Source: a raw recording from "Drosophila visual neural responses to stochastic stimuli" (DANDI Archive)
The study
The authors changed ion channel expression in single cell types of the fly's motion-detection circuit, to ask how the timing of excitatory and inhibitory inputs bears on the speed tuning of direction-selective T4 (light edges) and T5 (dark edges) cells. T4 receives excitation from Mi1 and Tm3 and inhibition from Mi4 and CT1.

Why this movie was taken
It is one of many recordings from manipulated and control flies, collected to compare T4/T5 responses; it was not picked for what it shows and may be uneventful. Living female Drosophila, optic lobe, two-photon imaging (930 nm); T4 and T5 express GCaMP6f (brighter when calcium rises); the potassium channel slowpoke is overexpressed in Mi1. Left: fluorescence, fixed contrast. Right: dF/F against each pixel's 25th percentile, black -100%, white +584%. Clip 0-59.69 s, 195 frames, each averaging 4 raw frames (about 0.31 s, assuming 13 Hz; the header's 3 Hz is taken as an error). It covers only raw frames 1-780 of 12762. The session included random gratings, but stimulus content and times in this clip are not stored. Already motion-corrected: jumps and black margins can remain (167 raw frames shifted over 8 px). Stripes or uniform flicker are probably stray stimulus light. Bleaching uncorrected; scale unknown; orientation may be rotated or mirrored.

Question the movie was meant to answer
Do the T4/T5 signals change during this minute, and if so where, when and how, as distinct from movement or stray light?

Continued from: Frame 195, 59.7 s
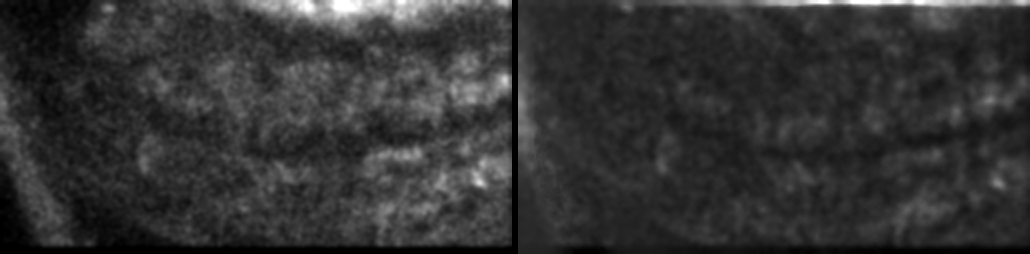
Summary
T4 and T5 compare inputs from neighbouring points in visual space and depolarise when light (T4) or dark (T5) edges move in their preferred direction. GCaMP6f reports the resulting calcium. Here these neurons stayed mostly near rest, broken by local bursts and by four waves of calcium that crossed the lobe in about 2 s each. From 0 to 7.7 s, displacement of the lobe dominated. A burst in strips on both sides of the dark seam rose from 8.6 s and ran down by 11.7 s. Waves then ran from the lobe's side toward its far edge at 12.0-14.2 s and 24.0-25.8 s, and in the opposite direction at 33.5-35.7 s and 45.8-47.7 s. Between them, small groups flickered at 15-20 s, a cluster rose at the far side from 22.2 s, a patch and forked process fired twice at 35.1-39.7 s, and weaker sites lit at 41.2-43.4 s and 49-50 s. After about five quiet seconds another burst in strips began at 57.5 s, was widespread by 58.8 s and mostly declined by 59.7 s. Repeated displacements interrupted this, notably at 31.4 and 40.3 s.

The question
Yes: T4/T5 signals change, locally and for roughly one to a few seconds per site, in neurites on both sides of the seam. The best evidence is the waves, whose bright front crosses much of the lobe while the seam and resting texture shift only slightly, and the burst at 36.9-39.7 s, which dims in place without blurring. Such ordered, unequal changes rule out uniform stray light and simple movement. Other flies in the set, including unmanipulated controls, show waves in the same directions at almost the same recording times, so a shared visual stimulus is very likely, although its content is not stored. Changes at 3.1-6.5, 25.2, 31.4 and 42.2 s are wholly or partly displacement, which could be brain movement or a jump in alignment. Missing tissue at 42.2 s is not inhibition. Which edges or gratings were shown, T4 versus T5 and any slowpoke effect remain unresolved.

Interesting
1. Waves in opposite directions used different strips below the seam: the two running toward the far edge lit mainly a deep strip, and the two running back lit one close to the seam. The lobula plate sorts T4/T5 terminals into layers by preferred direction (PMC7069908), so these strips may be layers with opposite preferences. Confidence is moderate to high that the strips differ and lower on their identity; above the seam no such split was clear. Aligning to stimulus times and registering the plane to an anatomical stack would test it.

2. The patch and forked process flared together at about 37.2 s and declined over about 2 s, slower than GCaMP6f usually decays after a brief event. Input may have outlasted the peak, or calcium clearance may be slow. The slow decline is fairly secure; its cause is not. Brief flashes with simultaneous voltage imaging, compared with controls, would help.

3. The bursts at 8.6-10 s and from 57.5 s rose along strips on both sides of the seam, without the waves' order across the lobe, and a control fly burst at nearly the same times. They may answer motion in a direction that does not run along this imaging plane. Confidence is moderate for a visual cause and low for the direction. Imaging several depths during known stimuli would test it.

